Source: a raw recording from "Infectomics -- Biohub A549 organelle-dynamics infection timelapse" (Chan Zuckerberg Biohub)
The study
The archive films live A549 human lung adenocarcinoma cells carrying fluorescent reporters on Mantis, a combined label-free and light-sheet microscope, in three conditions: uninfected (well B2), dengue virus at MOI 5 (B3) and Zika virus at MOI 5 (B4), 81 fields each for this marker.

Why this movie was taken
It is one field of the dengue well, part of a systematic collection and not chosen for what it shows. Left panel: fluorescence, green = CAAX-mScarlet (plasma membrane), magenta = H2B-IFP (nucleus). Right panel: label-free phase of the same field, one plane. There are 11 frames, 120 min apart, from 5 h to 25 h after infection (taking the archive's 'hours post perturbation' as the first frame); 0.260 µm per pixel. Fluorescence is a projection that may not span the cells' whole depth, reduced in size, at gamma 0.7 and fixed contrast; the brightest parts can saturate. Bleaching, drift and focus are not corrected. No channel reports which cells are infected, and fields of one well can overlap, so they are not independent replicates.

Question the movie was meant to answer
What, if anything, changes in the cells' membranes, nuclei, shape and number between 5 h and 25 h in the dengue well, and does it differ from uninfected and Zika wells?

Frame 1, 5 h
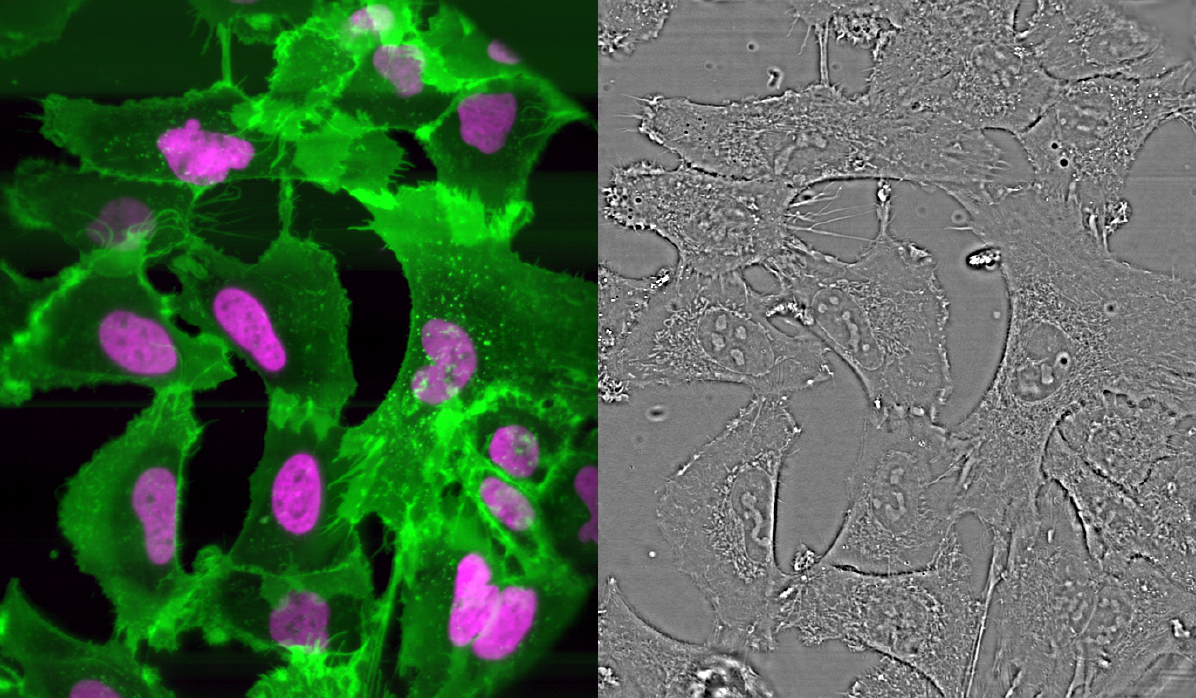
These A549 cells, a lung adenocarcinoma line, are still well spread and attached, and at 5 h they show no damage that can be pinned on dengue. CAAX-mScarlet, held in the inner leaflet by its lipid tail, outlines lamellae, ruffled edges and thin fibres bridging neighbours, probably retraction fibres left as cells pull apart. Membrane is brightest where cell margins overlap. Puncta in the large cell beside the central gap are probably endosomes, which carry this probe in uninfected cells too.

H2B-IFP marks chromatin. Most nuclei are smooth interphase ovals, with nucleoli clear in phase, and I see no condensed mitotic plates. One nucleus is knobbly and lobed, another deeply indented, and one pair touches, perhaps in a binucleate cell. Such irregularity is common in this aneuploid cancer line, so it is not evidence of infection.

In other work, dengue enters by endocytosis, then copies its RNA on remodelled ER in the cytoplasm, with progeny usually released from roughly half a day on. At 5 h, visible effects would be early. Neither reporter marks ER or virus, so the movie tests only later consequences: rounding, blebbing, chromatin condensation, cell loss, or altered division and spreading. The open gaps leave room for migration and growth.

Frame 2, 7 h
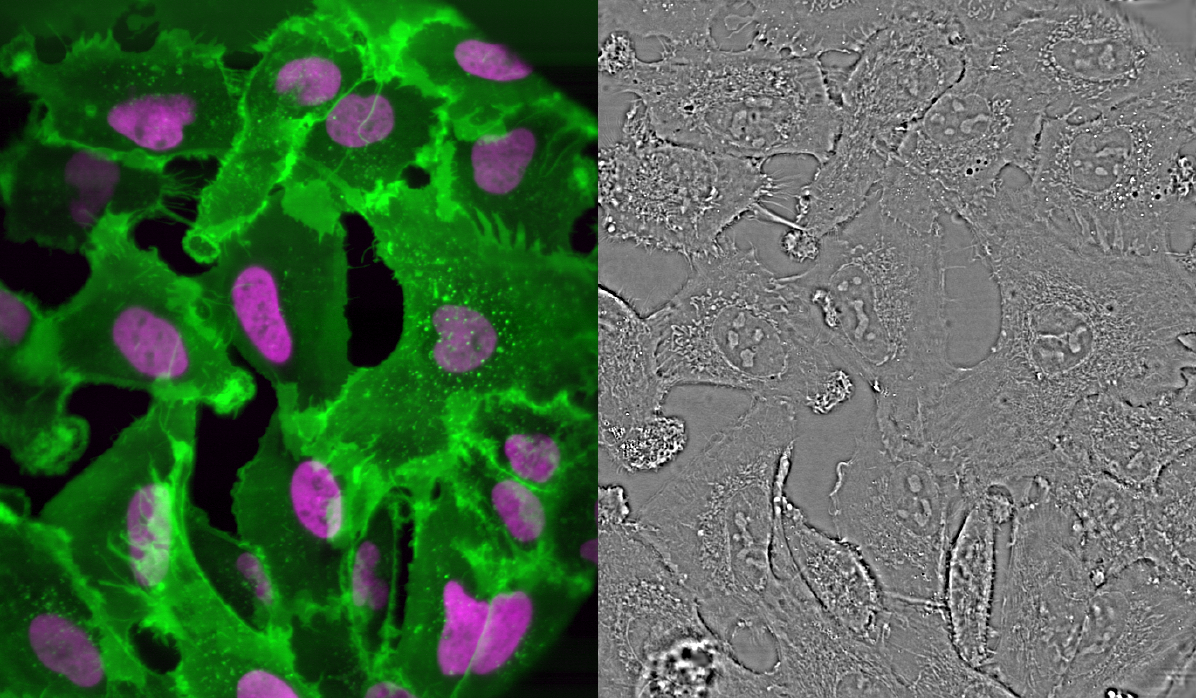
The cells are mainly spreading and migrating: over two hours the central cell and its large neighbour advance lamellae toward each other, narrowing the gap between them, and their margins overlap more below it. This probably reflects Rac- and actin-driven protrusion, and it argues against general cell collapse at 7 h. Several margins now end in ruffled, knob-like tips, granular in phase; these could be active ruffles or retracting ends, and the nuclei nearby stay smooth.

Near the bottom, two narrow, phase-dense cells with small, dim nuclei now flank the spot where one dim nucleus sat at 5 h, and a thin strand runs between them. They are probably fresh daughters joined by a cytokinetic bridge, although mitosis itself fell between frames and migration could also explain them.

The knobbly and deeply indented nuclei have both become smoother, so part of that irregularity was reversible deformation, perhaps from changing cell tension. Puncta still surround the large cell's nucleus. Nothing here is specific to dengue.

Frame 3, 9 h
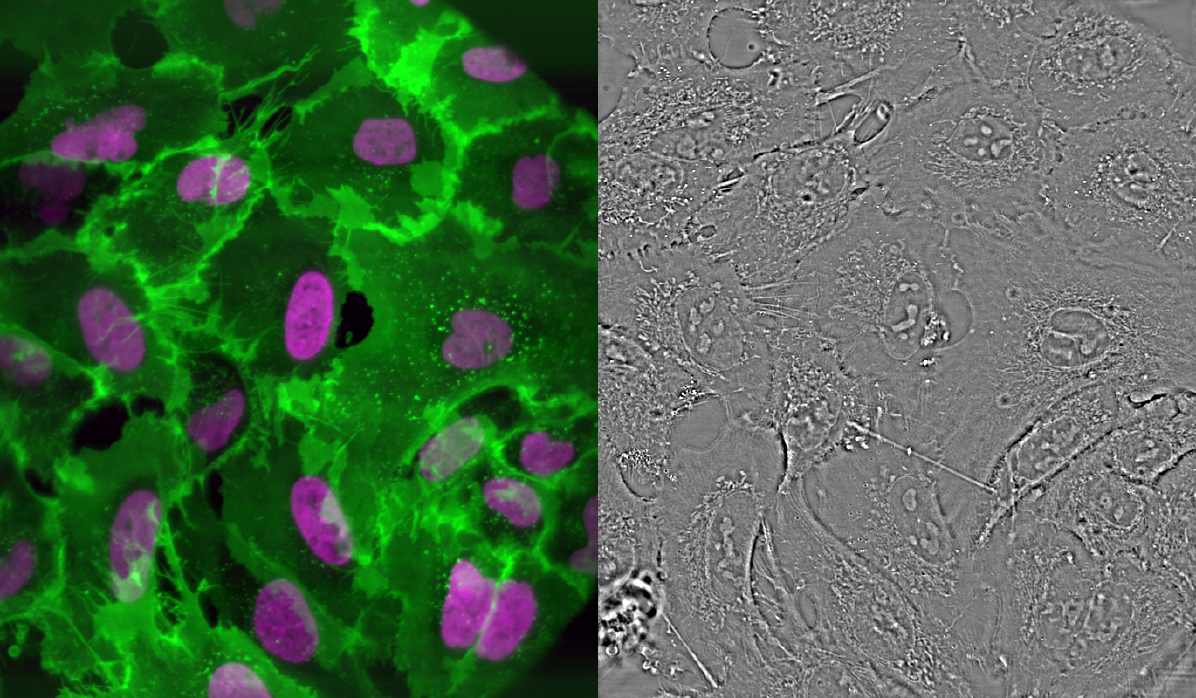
The two narrow cells from 7 h are behaving like post-mitotic daughters. They have moved apart, one into the gap left of centre and the other beneath the large punctate cell, yet a taut, much longer strand in phase still runs between them. Their nuclei look larger, as expected when chromatin decondenses and cells flatten in G1. This strengthens the cytokinetic-bridge reading and suggests that abscission is slow or unfinished, though a retraction fibre would look similar.

Elsewhere the sheet keeps closing. The central cell's nucleus shifts toward the shrinking gap, and lamellae overlap where open substrate was. The elongated cell with the knobbed end has moved toward that end and broadened, leaving CAAX-labelled fibres behind it. That knob was therefore probably a leading tip, not a retracting one.

Division, adhesion and motility evidently continue at 9 h, but not every cell looks sound. The dim nucleus at upper left has faded further since 5 h, and the small H2B lobe attached to it at 7 h is now a separate rounded piece. This could be early nuclear breakdown, or a micronucleus under a nucleus leaving the projection. A coarse refractile body at lower left, in view since 5 h, is probably a cell that died earlier. Neither can be attributed to dengue.

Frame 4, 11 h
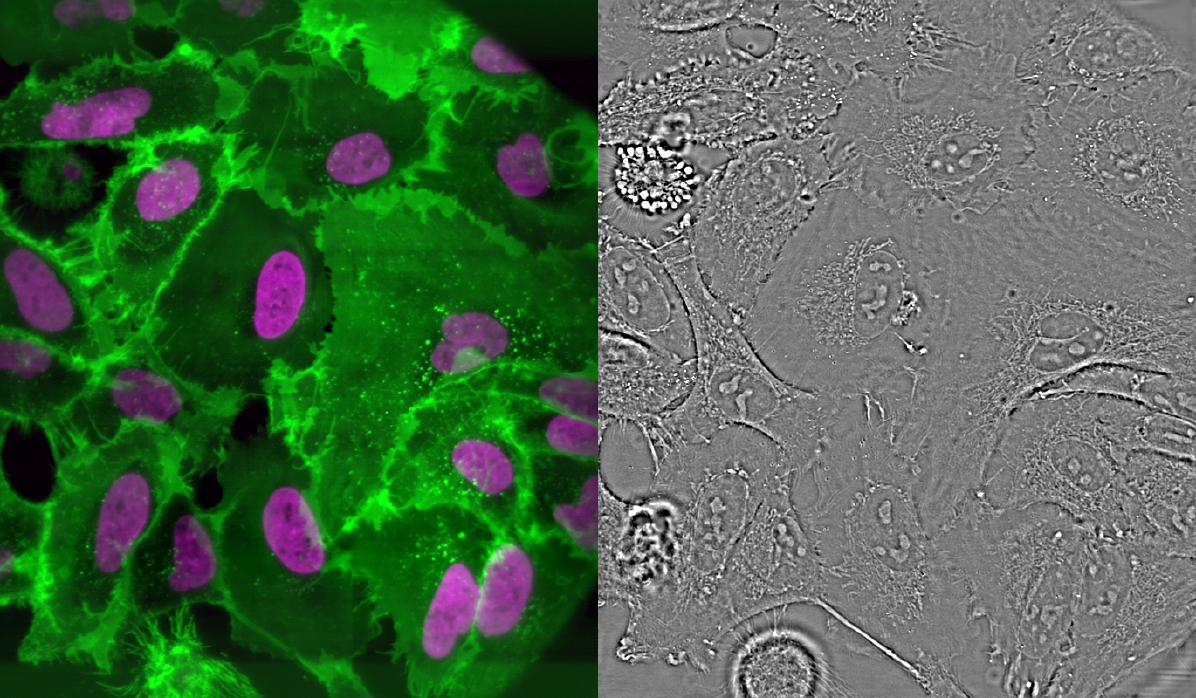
Most of these cells are still migrating and sealing the sheet, but two have rounded, perhaps for opposite reasons. At upper left, exactly where the flat cell with the fading, fragmented-looking nucleus lay at 9 h, a round body now holds coarse, refractile granules, weak CAAX signal and only a small H2B remnant. It is very probably that cell dying; a detached one drifting in is less likely. Another coarse body has lain at the lower-left edge since 5 h, so some death preceded this interval. Occasional death also occurs in uninfected cultures, so dengue need not be the cause.

At the bottom, a smooth, round cell stands above the phase plane amid spiky CAAX-labelled fibres. This fits mitotic rounding on retraction fibres, but its H2B is only a faint haze, so no chromosomes are visible to confirm it; they may lie above the projection or beyond the frame edge.

The long strand between the presumed daughters is gone, consistent with abscission or a snapped fibre. The central gap has shrunk to pinholes as the large cell's lamella meets its neighbour.

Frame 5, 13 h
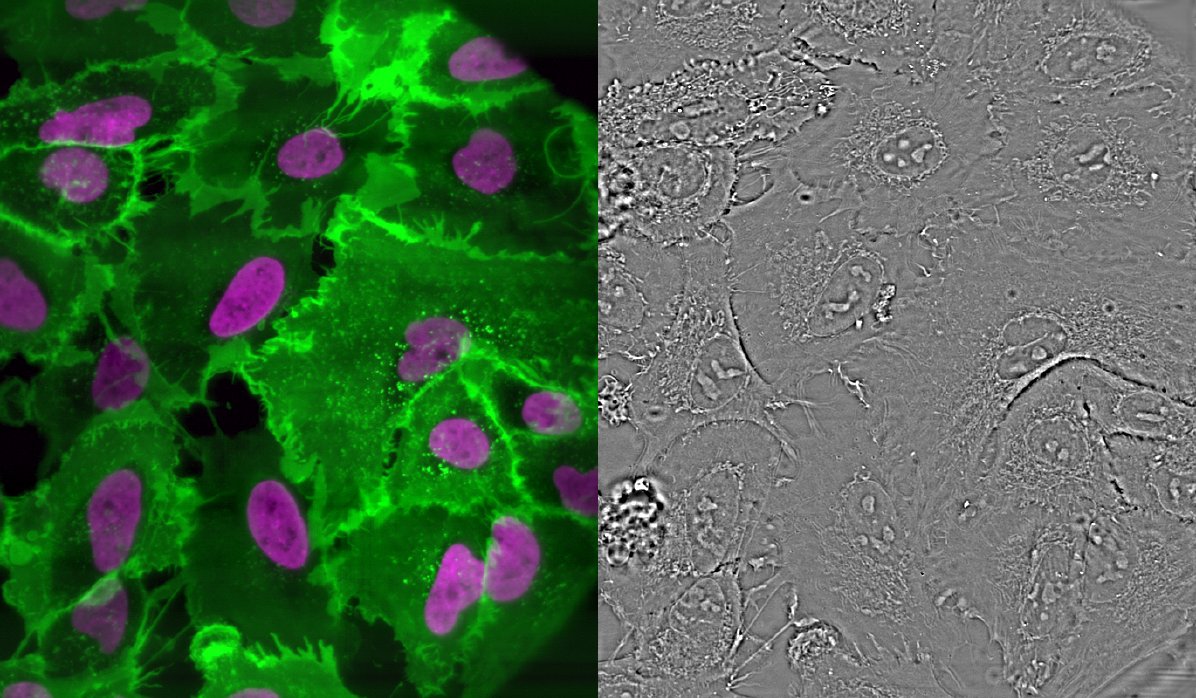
The sheet is still rearranging, so the closure described at 11 h was only temporary. The large punctate cell pushes a ruffled lower-left margin and its nucleus toward the central cell, yet pinholes along their contact widen and the gap below reopens, spanned by thin fibres. These cells probably form weak, changeable contacts, with protrusion and retraction competing.

The upper-left cell has moved into the space the granular body held. That body's H2B remnant is gone from there, and similar granules now sit at the field edge, so it was probably dead, loosely attached and pushed aside. The lower-left body persists without a clear nucleus.

At the bottom, the round cell has given way to a spiky, CAAX-rich margin with a nucleus cut off by the frame edge. It probably respread, which fits mitotic exit, but I cannot identify two daughters. A knob there is granular in phase and could be a bleb.

Other nuclei remain uncondensed, so dengue-specific damage is still not evident.

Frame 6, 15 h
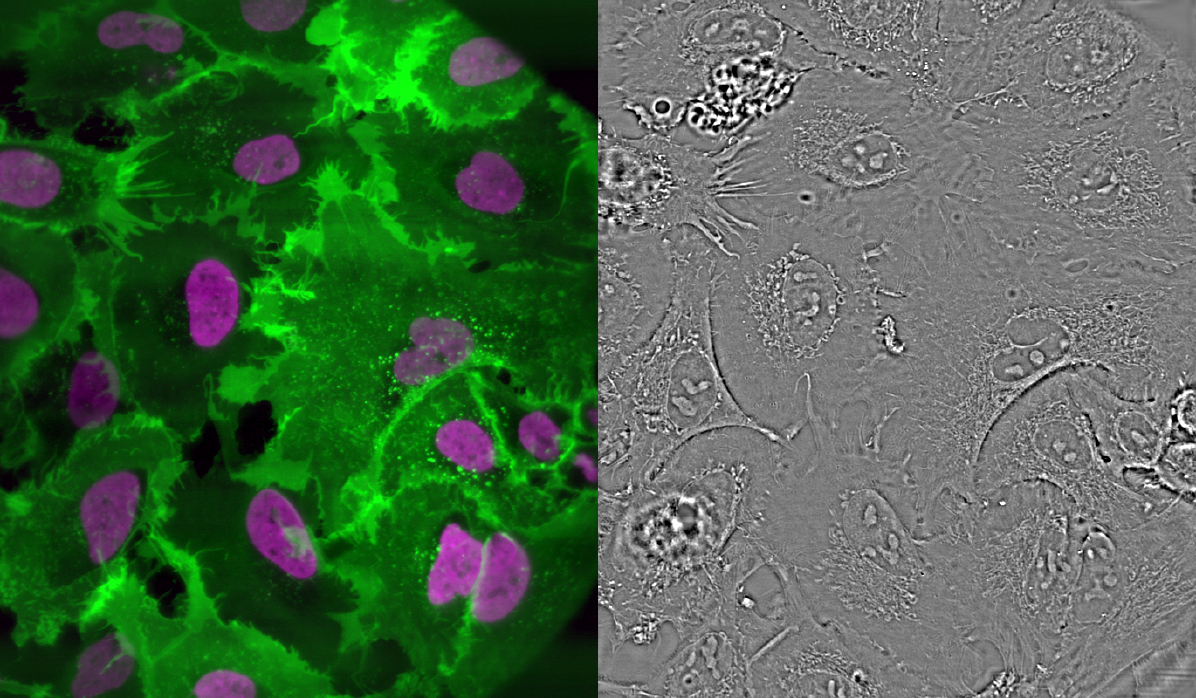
Protrusion and retraction continue side by side, but one attached cell has now died. At upper left, the cell with the knobbly nucleus, already dense and coarsely granular in phase at 13 h, has given way to a refractile granular body in the same place, with only faint H2B specks. This fits new death better than drifting debris. The dim bilobed nucleus just above belongs to another cell, whose nucleus lay with the same shape at the top edge at 11 and 13 h. Beside the remains, the cell with the rounder nucleus withdraws toward the field edge, leaving a fan of CAAX-labelled retraction fibres still anchored ahead of it.

Elsewhere the large punctate cell extends ruffled lobes over the central cell's edge as that cell's nucleus moves away and turns upright. The pinholes largely close and the gap below shrinks.

The lower-left body has shifted over an intact nucleus, so it is probably loose remains on a living cell. At the right edge, rounded cells with small, compact H2B could be fresh daughters, but the frame cuts them off.

The bottom cell is broad and flat, supporting respreading. A CAAX line separates the touching lower-right nuclei, favouring two cells over a binucleate one. Other attached nuclei remain uncondensed, so death is patchy, and nothing here reports its cause.

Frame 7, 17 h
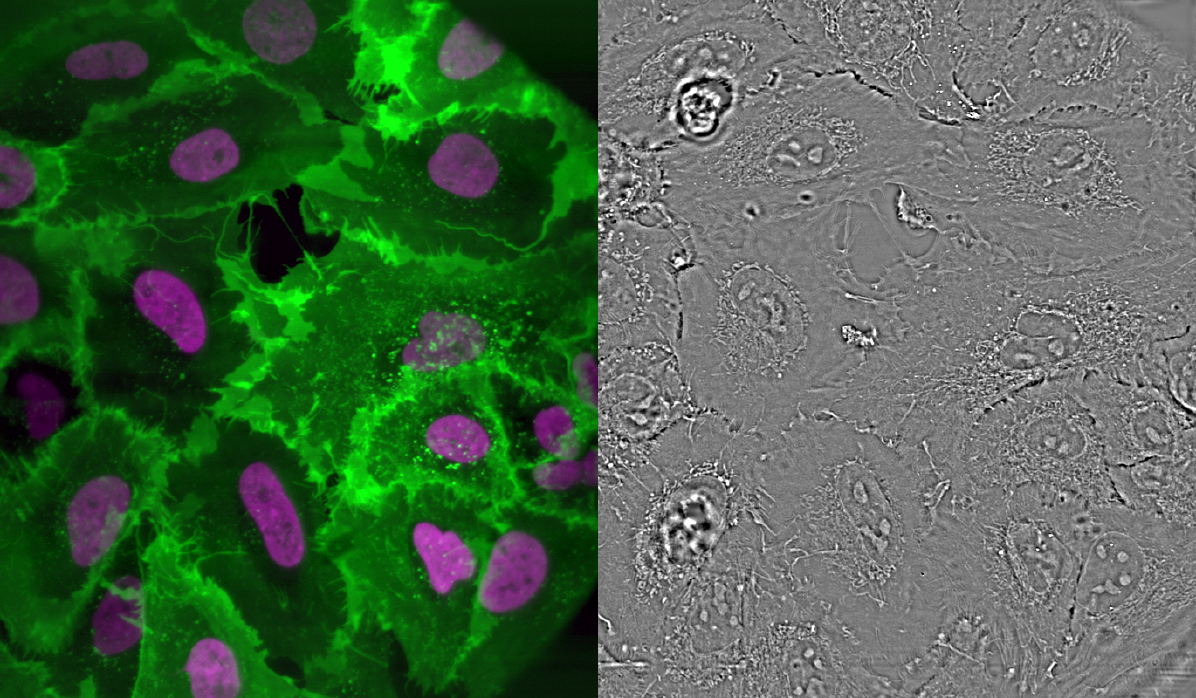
The upper and central cells are migrating the same way, toward the left edge, while the large punctate cell hardly moves. A hole has opened where these three cells met. CAAX-labelled fibres still cross it, so the cells probably pulled apart at weak contacts while staying tethered; a dying cell would more likely have left a remnant. The upper cell stretches into the space once held by the withdrawing left-edge cell, whose retraction-fibre fan is gone. Lower down, lamellae have closed the gap beneath the central cell.

The touching lower-right nuclei have separated, strongly supporting two cells, and one is now knobbly. The bilobed nucleus near the top has become a smooth oval, so these shapes keep fitting reversible deformation.

The upper-left remains of the cell that died by 15 h have become compact, with no clear H2B, consistent with condensing debris. The rounded cells at the right edge have given way to flat cells with dim, lobed nuclei, which fits daughters respreading after mitosis, though neighbours moving in from outside the frame could look the same. Attached cells show no pyknosis or general rounding at 17 h.

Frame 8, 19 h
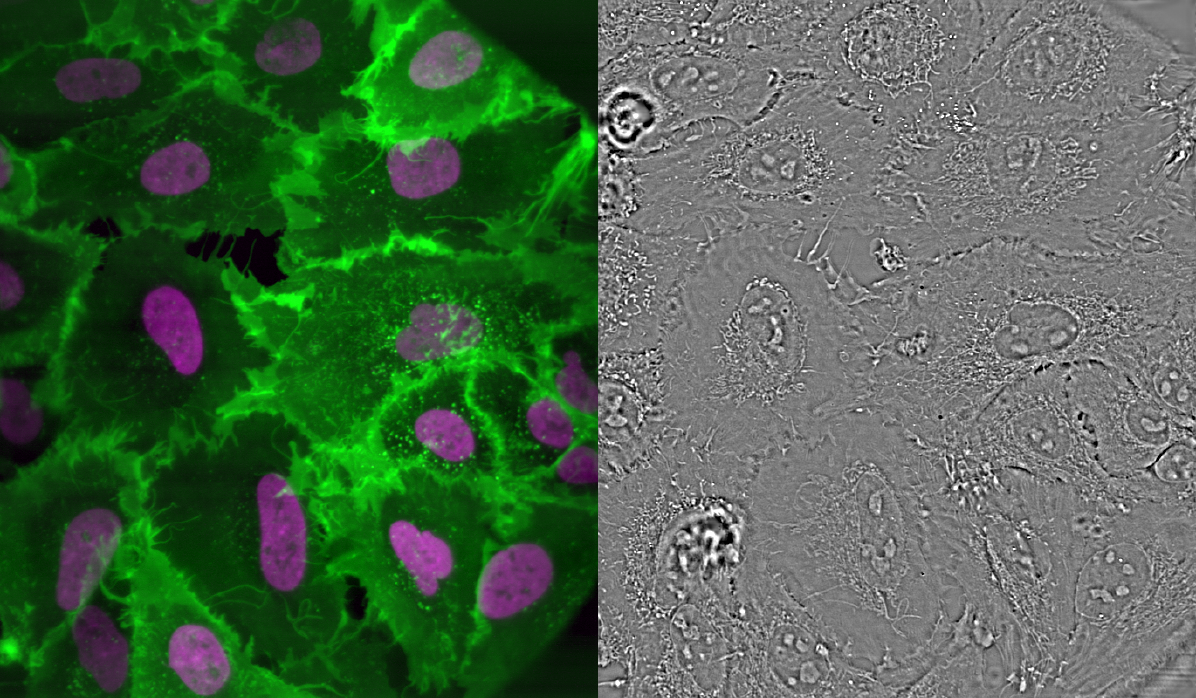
The upper cells are advancing into the hole from above while the sheet comes apart elsewhere, so contacts are being traded rather than lost overall. The hole is now shallower but reaches further left, along the border between the upper and central cells, and a second small hole has opened at that border's far end. Short CAAX-labelled tethers cross the larger hole, so those cells are probably peeling apart at scattered adhesion points. The upper and upper-right nuclei have moved left while the central one barely has, which suggests uneven pulling and argues against whole-field drift.

Behind the upper-right cell, fibres fan out near the field edge, probably anchored retraction fibres.

The large cell's puncta look more clustered beside its nucleus. This may be endosome transport, but focus or projection depth could contribute.

The upper-left granular body has moved to the field edge, supporting loose debris. Attached cells' chromatin remains uncondensed at 19 h, with no recognisable mitosis or dengue-specific damage.

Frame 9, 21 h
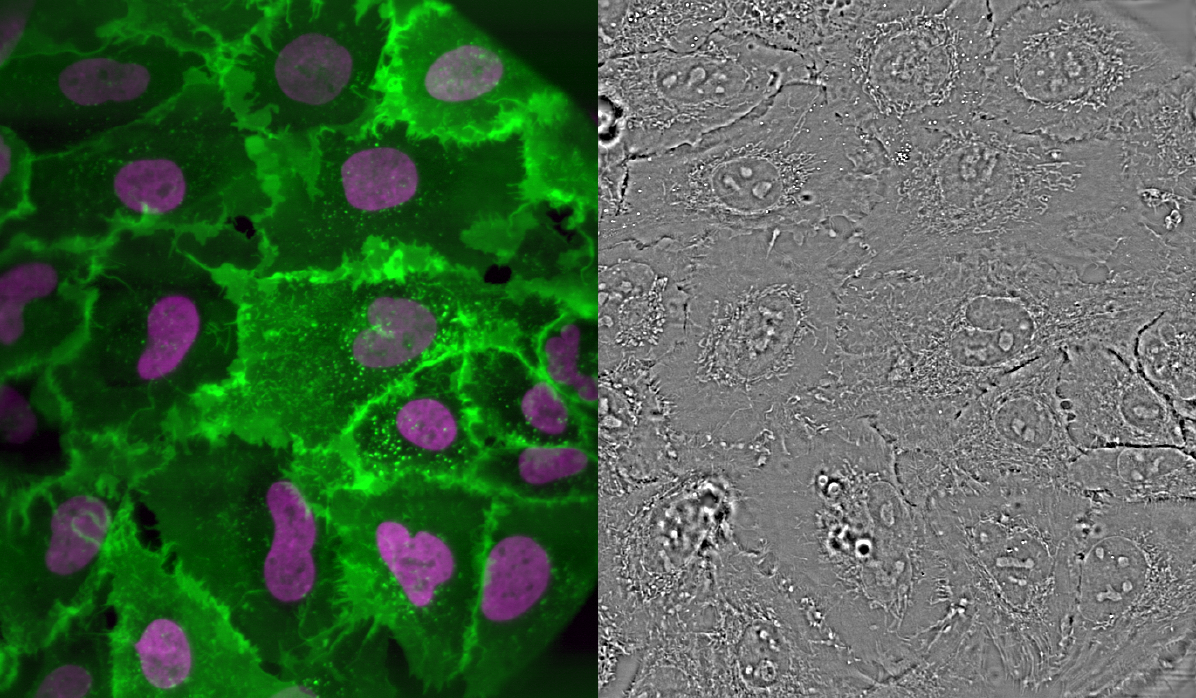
The upper cells have nearly sealed the large hole, leaving a pinhole at their junction with the central cell, but small gaps have opened behind the upper-right cell. Its nucleus and the large punctate cell's have moved left while the topmost one moved right, so this is cell movement, not field drift. The retraction-fibre fan has given way to a broad CAAX-labelled sheet, probably a neighbour's lamella following it.

The large cell has traded its lobed left edge for a straighter border. Its nucleus keeps the notch it has shown, more or less deeply, since 5 h, with CAAX-rich membrane there, perhaps endosomes near the centrosome or overlying membrane; a standing indentation suggests a persistent organelle or the cell's own architecture, not a new change. Puncta spread again into its lamella, so the 19 h clustering was not a lasting trend.

The elongated lower nucleus has bent and its right-hand neighbour is more deeply lobed, probably from tension. New refractile spheres lie over or in the elongated cell; debris, blebs or vacuoles are all possible. Its chromatin is uncondensed, so cell death, or dengue as the cause, cannot be inferred.

